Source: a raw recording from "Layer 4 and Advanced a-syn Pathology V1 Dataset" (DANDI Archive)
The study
The authors injected alpha-synuclein preformed fibrils, which seed Lewy-like aggregates, into mouse primary visual cortex (V1) and imaged neuronal calcium there in living mice, 3-6 months after injection in Scnn1a-Cre:GCaMP8s mice and later in another line.

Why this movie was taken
It is one of many runs collected to follow neuronal activity over months after injection. This is a spontaneous activity run in a live Scnn1a-Cre:GCaMP8s mouse, 4 months after injection; the file does not say whether it got fibrils or was a control. GCaMP8s, a calcium indicator targeted mainly to layer 4 excitatory neurons, brightens when they fire; it does not label aggregates. Two-photon, one imaging plane. Left: fluorescence, fixed contrast. Right: same field, rise above each pixel's 30th percentile in this clip (dF/F), black 0% to white +148%; fine speckle is noise, embossed edges are tissue motion. The clip is 59.6 s (150 frames, 0.4 s apart, each averaging 4 raw frames at 10 Hz), from raw frames 2070-2669 of 3000, so brief events are blurred. Frames were rigidly aligned and smoothed; bleaching was not corrected. No stimulus times are given. Scale not recorded; the picture may be rotated or mirrored.

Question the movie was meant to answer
Which cells in this field change in calcium signal without a reported stimulus, when, how often, and are the changes shared between cells?

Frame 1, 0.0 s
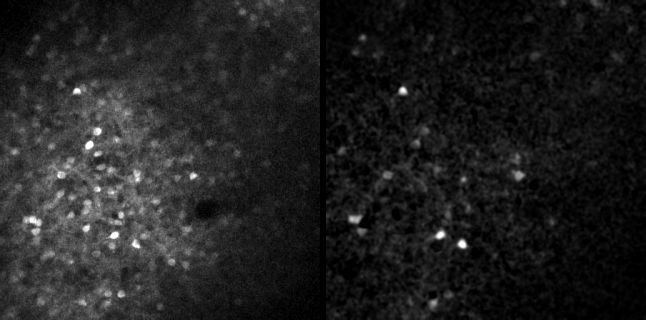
The system is a patch of excitatory neurons, mainly layer 4, in the visual cortex of a living mouse. In V1, layer 4 cells receive thalamic input from the eye and excite one another and the upper layers, while local inhibition, unlabelled here, keeps firing sparse. When a cell spikes, calcium enters through voltage-gated channels and binds GCaMP8s, then is pumped out; the indicator reports this with a fast rise and a slower decay, so a bright soma has usually fired recently. Seeded alpha-synuclein aggregates could disturb synapses and excitability, but this animal's treatment is unknown and aggregates are invisible here. The run asks which cells fire without a reported stimulus, and whether they do so together.

At the start the network is sparsely active on a weakly raised background. Three somata stand more than 100% above their own baselines, one with a faint process attached that is probably a dendrite, and a scattered handful are moderately raised. Most labelled cells stay near baseline, which argues against a population-wide burst, but the neuropil, a mix of dendrites and axons, is about 12% up across both the patch and the sparse tissue. Several somata are bright in raw fluorescence yet little raised, so their brightness probably reflects indicator level or sustained calcium. The dark, cell-free spot beside the labelled patch is probably a blood vessel. One frame cannot show whether the active cells rose together.

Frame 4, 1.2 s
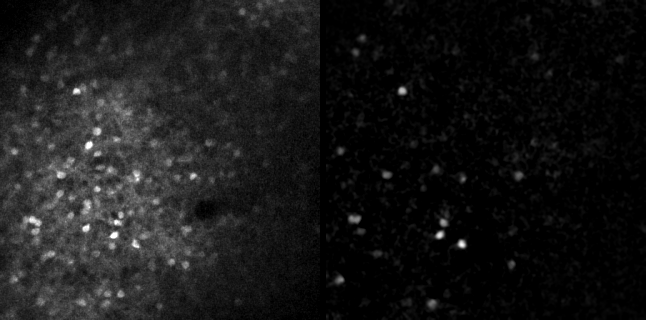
The network is relaxing from a weak shared rise while a few cells begin firing on their own schedules. The neuropil loses its whole 12% elevation by 1.2 s, probably because summed local and incoming activity declines, although a small focus shift could contribute. The three strongest cells dim together over the same second, each losing about a fifth to a quarter of its rise. Part of that shared loss may be neuropil light falling on the somata, so it need not mean that all three slowed their firing at once. They remain well raised, which suggests continued spiking or slow clearance of a large calcium load.

Against that decline, a soma beside the process-bearing cell switches on between 0.4 and 0.8 s and stays raised, and another at the edge of the field appears by 0.8 s. A third, in the sparse margin below the vessel, climbs only modestly. Two neighbours higher in the patch fade to near baseline. These staggered onsets argue against one synchronous burst.

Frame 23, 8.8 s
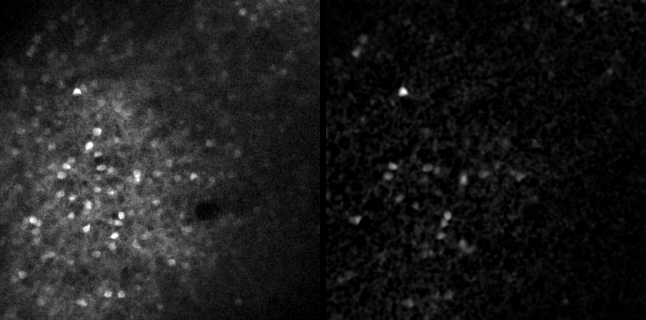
A brief rise in shared activity recruits a small set of neurons, after which activity passes among small groups rather than through the whole patch. The neuropil rises about 10% at 1.6 s, and from 1.6 to 2.4 s several separate somata climb with it: one in the central cluster, already raised, becomes the strongest in the field, one to its left flashes for about 2 s, and one of an adjacent pair nearer the field's edge switches on. The central cell's immediate neighbour follows and peaks near 2.8 s. Common input probably pushed these cells to fire together. The central two then subside over several seconds, long enough to suggest repeated spiking rather than a single spike.

In the edge pair, one cell leads from 2.4 to 4.8 s and its partner peaks around 6.4 s, so proximity does not guarantee shared timing. The neuropil around this pair brightens at 2.4 s, probably from active local dendrites and axons. Broader rises at 4.4 to 5.6 s and at 8.8 s could be shared input or slight tissue movement, since some somata look distorted at 8.8 s.

The isolated cell above the patch dims, then climbs again to become the strongest at 8.8 s as the central cluster wanes. A cell in the margin well above the vessel is raised only from about 5.6 to 7.2 s.

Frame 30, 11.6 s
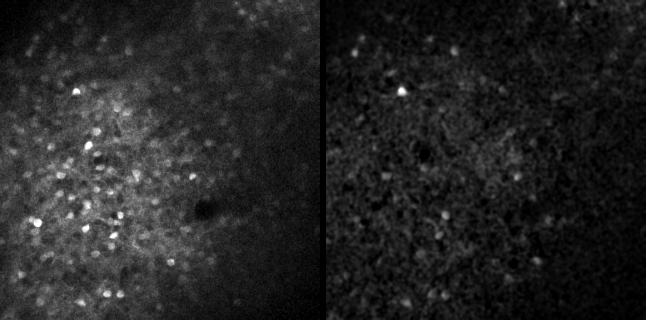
One isolated neuron above the patch stays strongly raised throughout, while the surrounding network goes quiet and then shows a diffuse rise during which another neuron switches on. Holding that level for nearly 3 s probably takes continued spiking, since one brief GCaMP8s transient should have faded noticeably.

The moderately raised somata across the patch weaken together through 10.8 s, and the neuropil sinks to its dimmest of this interval. At 11.2 s the neuropil rises broadly, reaching about 17% by 11.6 s in the patch and as much in the sparse tissue, with little matching recruitment of somata. This could reflect input that leaves most cell bodies below firing threshold, though so uniform a rise could also be partly optical.

One cell does respond strongly. In a touching pair at the patch's left margin, the right-hand soma begins to brighten at 11.2 s and by 11.6 s its raw fluorescence is at least 1.8 times its level at 10.8 s, near the top of the display. The soma just below keeps its place and brightness, so this is probably a burst of spikes rather than displacement alone. The rise map hardly shows it, because the baseline there is a percentile of the whole clip and does not match this cell's dim state. A soma far above the patch also appears at 11.6 s.

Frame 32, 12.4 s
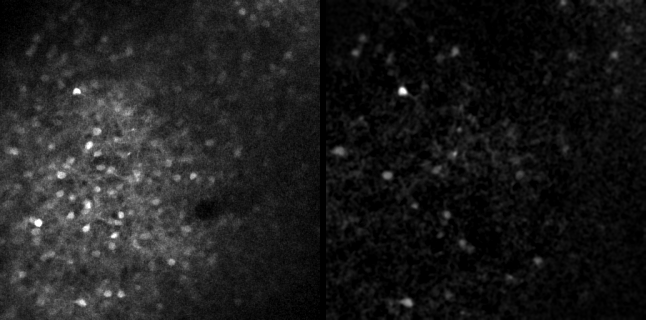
The shared neuropil rise ends within this interval while individual neurons carry on at their own pace. The neuropil stays raised at 12.0 s and drops to about 5% across most of the patch by 12.4 s, leaving a faint remnant in its upper part. It therefore lasted about a second, which fits a brief wave of input to dendrites and axons. A slight, brief displacement near the peak may have steepened the drop.

Against that fall, the left-margin soma that lit up at 11.6 s stays at the top of the raw display after the wave has gone, so it is probably still spiking or clearing a large calcium load. Another soma at the left margin and one near the lower edge strengthen by 12.4 s, and one in the left of the patch rises at 12.0 s and holds. These staggered gains probably reflect new spiking, although displacement could contribute. One of two neighbours in the central cluster fades.

The isolated neuron remains strongest in the rise map, now with a faint process, probably a dendrite. A smaller bright point in the upper patch looks too small for a soma and may be a dendrite crossing the plane.

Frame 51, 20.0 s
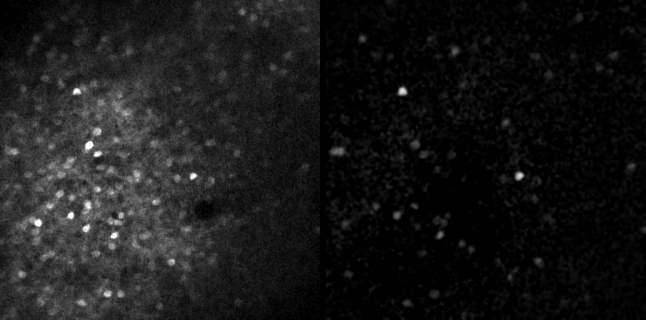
Different small sets of neurons join successive rises in neuropil activity, so the sharing is partial and changes membership. By 13.6 s the neuropil is raised in the upper patch, where a faint remnant lingered at 12.4 s, while the lower-edge soma peaks and two cells above and beside the patch light up. The rise broadens to a peak at 14.4 s, when the process-bearing cell low in the patch, strong at the start of the clip, fires again, the cell above the vessel jumps, and a soma left in the patch brightens with them.

This rise has faded by 15.6 s. A second, more diffuse one comes as two pulses, at 17.6 and 18.4 s, and has collapsed by 19.2 s. The isolated neuron climbs back to full strength between 17.6 and 18.8 s after fading for several seconds, and a pair near the lower edge brightens together by 18.8 s. Common input probably pushes whichever cells are near threshold to fire, though tissue movement could add to the diffuse changes.

Timing also varies between cells: the one above the vessel stays raised through 20.0 s, probably by repeated spiking, while the process-bearing cell declines slowly, with a partial revival in the second rise.

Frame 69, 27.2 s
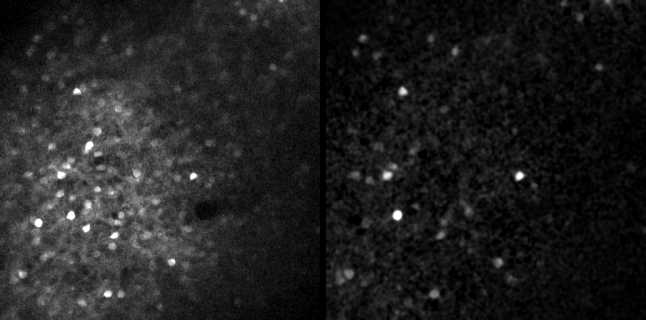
Several separated neurons now climb together while the neuropil is repeatedly raised, though they still involve only a minority of cells. The network is very quiet at 21.2 to 21.6 s. A brief neuropil rise at 22.4 s comes with a transient in the process-bearing cell low in the patch, which fades from there, and a sharp recovery of the cell above the vessel. The neuropil sinks again by 23.6 s, then rises in three pulses, at 24.8, 26.4 and 27.2 s, the last about 12%.

During these pulses, a soma left in the patch jumps at 24.8 s and builds to the strongest in the field by 26.4 s, then holds, so repeated spikes are probably adding calcium faster than the cell clears it. Two adjacent somata higher up begin to rise near 25.2 s, and one of them becomes strong by 27.2 s. The isolated neuron and the cell above the vessel dip, then recover. Common input is likely, with recurrent excitation a possible contributor. Dark somatic spots at 27.2 s suggest displacement, which could alter the weaker signals.

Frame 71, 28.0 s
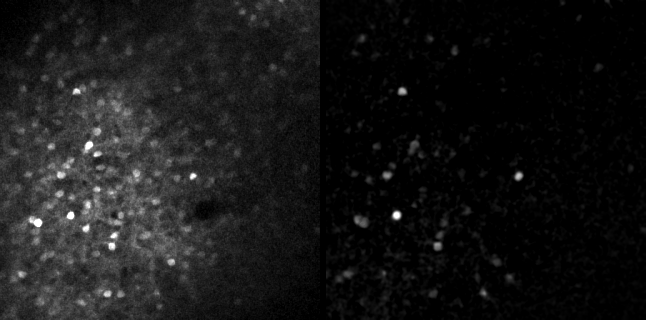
The shared rise collapses within 0.8 s, just as the imaged plane begins to change, so new and lost cells need caution here. The diffuse elevation leaves the sparse tissue first, at 27.6 s, and is gone from the patch by 28.0 s. Because it had also covered tissue with little label, part of it may have been a focus or background-light change rather than neuropil activity, a caution for the earlier broad rises too. The fine texture of the whole field, including sparse regions, also starts to shift between 27.2 and 27.6 s, which points to a small movement in depth.

The soma left in the patch stays strongest, so it is probably still spiking or clearing a large calcium load. The two adjacent somata above it fade, and the isolated neuron and the cell above the vessel lose about a quarter and a third of their rises.

Meanwhile a lower-patch soma touching the process-bearing cell switches on at 27.6 s and holds, while the process-bearing cell fades. At the left margin, the dim partner of the persistently bright soma also rises by 28.0 s. Abrupt onsets within 0.4 to 0.8 s fit new spikes, but a depth shift could trade one neighbour for another in the same way.

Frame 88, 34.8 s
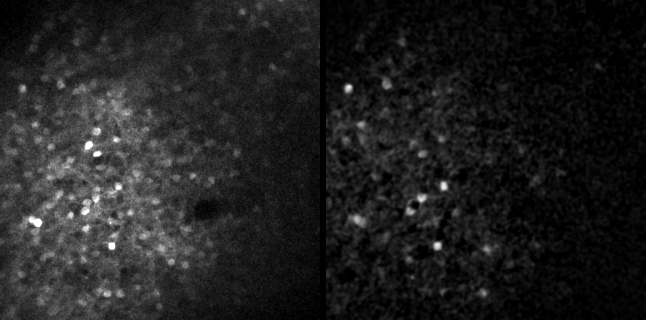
The set of bright neurons changes: the earlier leaders fade, then a broad rise accompanies others. The isolated neuron, the cell above the vessel and the soma left in the patch have lost more than half of their signal by 30.4 s, and none has clearly recovered by 34.8 s. The first two halve in roughly 2 s, whereas the GCaMP8s half-decay is about 0.2 s in fly neurons (PMC10060165), so spiking probably tapers off or a large calcium load clears slowly. However, the tissue's fine texture keeps moving away from its earlier pattern across the field from 28 to 35 s, and adjacent cells swap brightness in more than one place, so a depth shift probably exaggerates both the losses and the gains.

The lower-patch soma beside the process-bearing cell peaks near 30.8 s, dips by about 40% at 32.0 s and is strong again at 34.8 s, so it is probably firing in repeated bouts.

A neuropil rise at 30.8 s comes with one upper-patch soma switching on, which peaks at 31.2 s and fades over several seconds. By 34.8 s the neuropil rises about 14% in the patch but less in sparse tissue, which favours shared neural input over a background-light change. Three central somata brighten with it; the strongest was creeping up from 32.4 s and jumped at 34.4 s, before the diffuse rise, so the wave did not start its firing. A cell at the upper-left margin, raised since about 31.6 s, strengthens too. Two of the central somata flank a dark spot, so displacement may exaggerate their gains.

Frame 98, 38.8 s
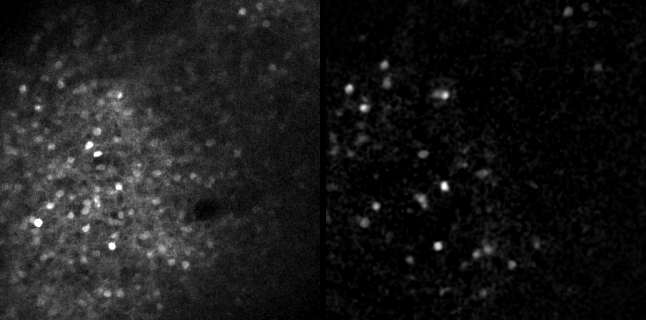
The broad neuropil rise ends while a few neurons stay active, so sustained somatic firing is at least partly separable from shared input. The neuropil remains raised through 36.0 s and has halved by 36.8 s. One central soma dips, then jumps at 36.4 s to become the strongest in the field through 38.0 s, probably through renewed spiking begun as the wave was already declining. The upper-left marginal cell stays strong until weakening at 38.8 s, and the lower-patch soma remains raised, extending an elevation of more than 10 s that probably needs repeated spikes.

A second neuropil rise at 38.0 s is nearly as large in the patch and at least as strong in the sparse tissue beside the vessel, so part of it may be optical. It is gone by 38.8 s. An upper-patch soma and two on the left, faintly raised at 38.0 s, jump at 38.4 s and stand out as the diffuse signal falls, so that wave may have helped recruit them. At the left margin the dimmer of the touching pair fades gradually from 35.6 s while its partner stays at the top of the raw display, as expected if only one of the two keeps firing.

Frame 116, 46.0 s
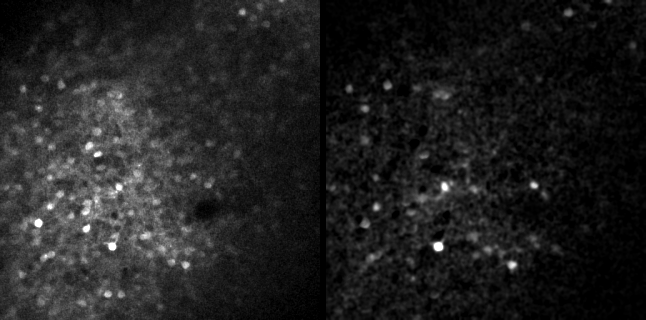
Sustained firing in a few neurons outlasts the network's quiet spell, then another broad rise coincides with a new burst in one of them. The neuropil rises once more at 39.6 to 40.4 s, declines through 41 s and stays mostly low until 44.0 s, apart from a small pulse at 42.8 s. A central soma holds near the top of the range throughout and through 46.0 s. Keeping that level across the lull probably takes repeated spiking driven by inputs to that cell rather than by a patch-wide wave. The upper-patch pair and the highest left-hand soma instead fade within a few seconds, as expected when spiking slows.

The lower-patch soma declines to less than half its peak by 43.6 s, then jumps between 45.2 and 45.6 s to the strongest in the field, probably a fresh burst on incompletely cleared calcium. A soma closer to the vessel, a neighbour of the formerly active cell above the vessel, climbs from a faint level at 44.4 s, just ahead of the diffuse rise at 44.8 s, and stays strong through 46.0 s. The earlier vessel cell itself remains quiet. In the sparse margin below the vessel, another soma ramps up slowly over this interval and steepens by 46.0 s.

The diffuse rise at first covers sparse tissue as strongly as the patch, so it may be partly optical, but by 46.0 s it reaches about 22% around the central soma against 7% in sparse tissue, favouring local neuropil activity. Dark spots beside the lower-patch soma suggest some displacement, which could inflate its jump.

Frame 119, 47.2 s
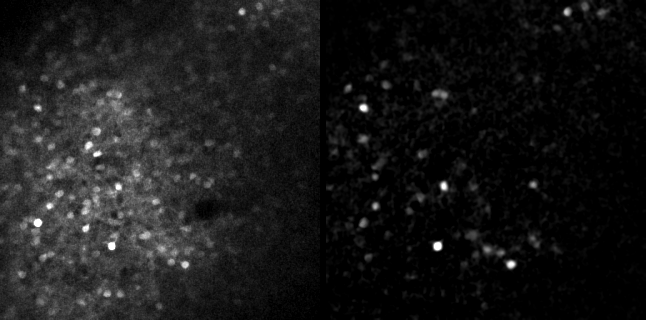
The network's diffuse activity shuts off while a few neurons keep their calcium high, so their firing again does not depend on a patch-wide rise. The neuropil falls in the sparse tissue first, at 46.4 s, then across the patch, and is near its floor by 47.2 s. The lower-patch soma stays at the top of the range and the central soma dims only slightly, probably through continued spiking, though a large, slowly cleared calcium load could also hold them up this long. A faint process at the lower-patch soma is probably a dendrite. The soma in the sparse margin below the vessel also strengthens to near their level.

Against the fall, an upper soma at the patch's left margin climbs from moderate to very strong between 46.0 and 46.8 s and holds, probably a new burst begun as the shared rise waned. A touching pair at the top of the patch brightens at 46.4 s and fades slightly by 47.2 s. The isolated neuron above the patch, dominant early in the clip, stays at its floor. The soma close to the vessel fades steadily to just over half its peak, as if its spiking is slowing.

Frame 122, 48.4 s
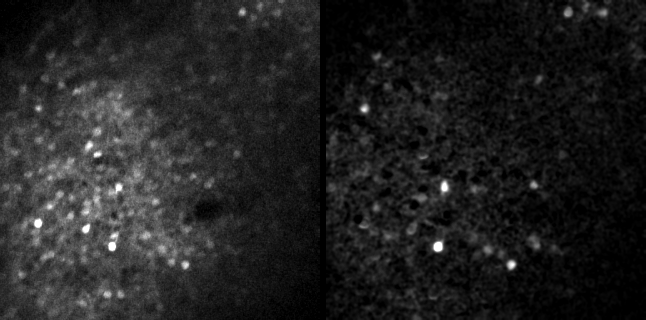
A quiet network starts another diffuse rise while a few neurons keep their calcium high, so their elevated state spans both the lull and its end. The neuropil stays near its floor through 47.6 s, lifts faintly at 48.0 s and rises about 14% across the patch by 48.4 s. No silent soma becomes strong, but the soma close to the vessel, fading until now, turns upward with the rise. Shared input to dendrites and axons, mostly below firing threshold, would look like this. However, dark spots paired with bright crescents appear on several somata at 48.4 s, and the fine texture of the whole field begins to change, so the tissue has also moved and movement may account for part of the rise.

The lower-patch and central somata remain the strongest, and the one in the sparse margin below the vessel also holds, probably through continued spiking. The upper left-margin soma instead weakens from about 48.0 s, consistent with a burst ending and calcium being cleared. Several moderate cells below it fade over the same second, but some decline as crescents form, so displacement may exaggerate their loss.

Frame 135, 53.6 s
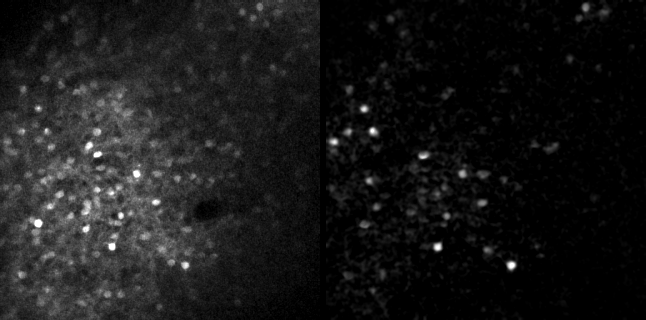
The network passes activity from one small group of neurons to another during a longer shared rise that is also the clip's most unsteady stretch. The diffuse rise peaks at 48.8 s and has mostly faded by 50.0 s, with one left-side soma flaring at 49.2 to 49.6 s. The long-active central soma falls over the same interval to about 40% of its peak by 51.2 s and lingers there, so its firing has probably slowed rather than stopped; the soma close to the vessel fades to near baseline.

The neuropil rises again from 50.4 s and stays up to 52.8 s. One soma of the old central cluster, active with its neighbour near 2 to 4 s, leads at 50.4 s; two others nearer the vessel follow by 51.2 s, and the old neighbour rejoins more weakly by 51.6 s. The three strongest hold through 52.0 s, then decay with time constants of about 2.5 to 3 s, slower than the indicator alone, so spiking probably tapers. A separate group along the left side, including the soma that flared at 49.6 s, becomes strong together at 52.8 s and largely outlasts the neuropil's collapse by 53.6 s. This staggered recruitment fits shared input reaching local groups at different times, with some cells paired again.

Embossed texture at 51.2 s and a change of fine texture since 48.4 s show tissue motion. The lower-patch soma and the one in the sparse margin below the vessel dip and recover around it, probably partly through displacement, and the left group's gains may be exaggerated likewise. The strongest of the three stays bright and compact in raw fluorescence throughout, favouring real calcium entry.

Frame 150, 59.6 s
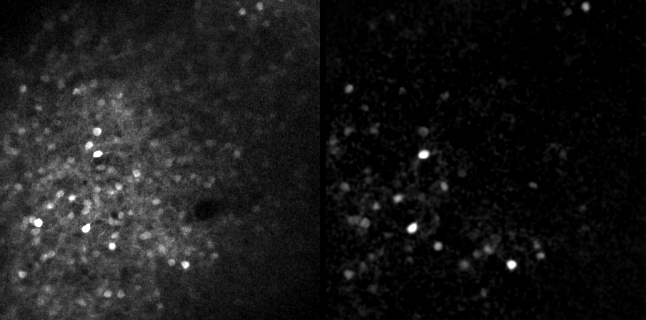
The network settles into a quiet spell, then a diffuse rise coincides with strong recruitment of a few neurons as the clip ends. The left group and the three cells near the vessel fade over 53.6 to 55.6 s, as expected when spiking slows. The soma in the sparse margin below the vessel stays near the top of the range, probably through repeated spiking, while the lower-patch soma declines to a moderate level. Firing does not stop in the lull: the long-active central soma, low since 54 s, climbs again to about 90% above baseline by 57.2 s with little neuropil change, so it can be driven without a patch-wide wave.

At 58.4 s the diffuse signal lifts by about 12%, and in the same frame a soma left of the lower-patch cell, faint since 56.8 s, brightens sharply. An upper-patch soma follows from 58.8 s. By 59.6 s the diffuse signal is gone, but both are very strong. Shared input may have tipped them into bursts. However, the rise also covers sparse tissue and comes with dark spots, and the upper soma had shrunk to a thin sliver when the whole field stepped slightly at 54.8 s, so its recovery may partly be a return to the plane.

Across the clip, coactivity is recurrent but partial, with changing membership.

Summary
Excitatory neurons, mainly in layer 4, combine thalamic and recurrent input. Spikes admit calcium, which GCaMP8s reports as a fast rise and slower decay. Here a small, changing minority was active while most somata stayed near their own baselines. An isolated neuron above the patch dominated around 9-12 s, returned by 18.8 s and faded from 28 s. A left-margin soma switched on at 11.2-11.6 s, seen in raw fluorescence rather than the rise map, and was mostly at the display ceiling to the end. A left-patch soma led a shared climb from 24.8 to 27.2 s. A lower-patch soma rose at 27.6 s, fluctuated, and jumped again at 45.6 s. A central soma jumped at 34.4 s, held high from 36.4 to about 49 s, fell to about 40% of its peak by 51.2 s and partly revived at 57.2 s. Groups near the vessel and on the left followed at 51.2 and 52.8 s, and two other somata led at 59.6 s.

Diffuse rises of roughly 5-18% recurred every few seconds, probably summed neuropil activity, but some came with tissue motion. The tissue's fine texture changed across the whole field around 28, 49 and 54.8 s, so small shifts of the imaged plane probably exaggerate the turnover of cells, especially at 28 s.

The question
The movie answers partly. The clearest changing cells are the isolated neuron (0.0, 12.4 and 28.0 s), the cell above the vessel (27.2 s), the left-patch soma (28.0 s), the left-margin soma (from 11.6 s), the lower-patch soma (30.8 and 47.2 s), the central soma (47.2 s) and the two leaders at 59.6 s. Several rise repeatedly, for seconds to more than ten seconds. The background shows about two dozen diffuse rises, but per-cell event rates need traces corrected for motion in depth. Sharing is partial: several cells climbed together at 1.6-2.4, 14.4, 24.8-27.2, 34.8 and 50.4-52.8 s, mostly with different members and staggered onsets, although one adjacent central pair was active together at 2-4 s and again near 51 s. No frame shows the whole population active. Treatment effects cannot be judged.

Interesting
1. A few somata stay raised for over ten seconds, outlasting quiet neuropil (lower-patch and central somata, through 47.2 s). Others fade with time constants of about 2.5 to 3 s, much slower than the indicator's half-decay of about 0.2 s in fly neurons (PMC10060165). This could mean repeated, slowly tapering firing, or impaired calcium clearance. I am confident of the elevation, not the cause. Full-rate traces with decay fits, targeted electrical recording and comparison of fibril and control mice would test it.

2. Diffuse rises recur, often with few somata recruited. In other mouse V1 recordings neuropil activity is coherent over at least 200 micrometres (PMC5519560), so they could be shared input linked to arousal, or brain motion. My confidence is low to moderate. Recording pupil and running, and adding a static red label to measure depth shifts, would separate these.

3. The left-margin soma rises at least 1.8-fold within 0.8 s at 11.2-11.6 s, dims partly near 16 s, and is then at or near the display ceiling for over 40 s. The rise map misses this because the cell is bright for most of the clip, so its baseline is its active state. Lasting high firing, failing calcium control or poor health could explain it. The step is clear, its meaning uncertain. A longer recording, nuclear-filling checks, spike blockade, and later staining for phosphorylated alpha-synuclein in the same cell would help.

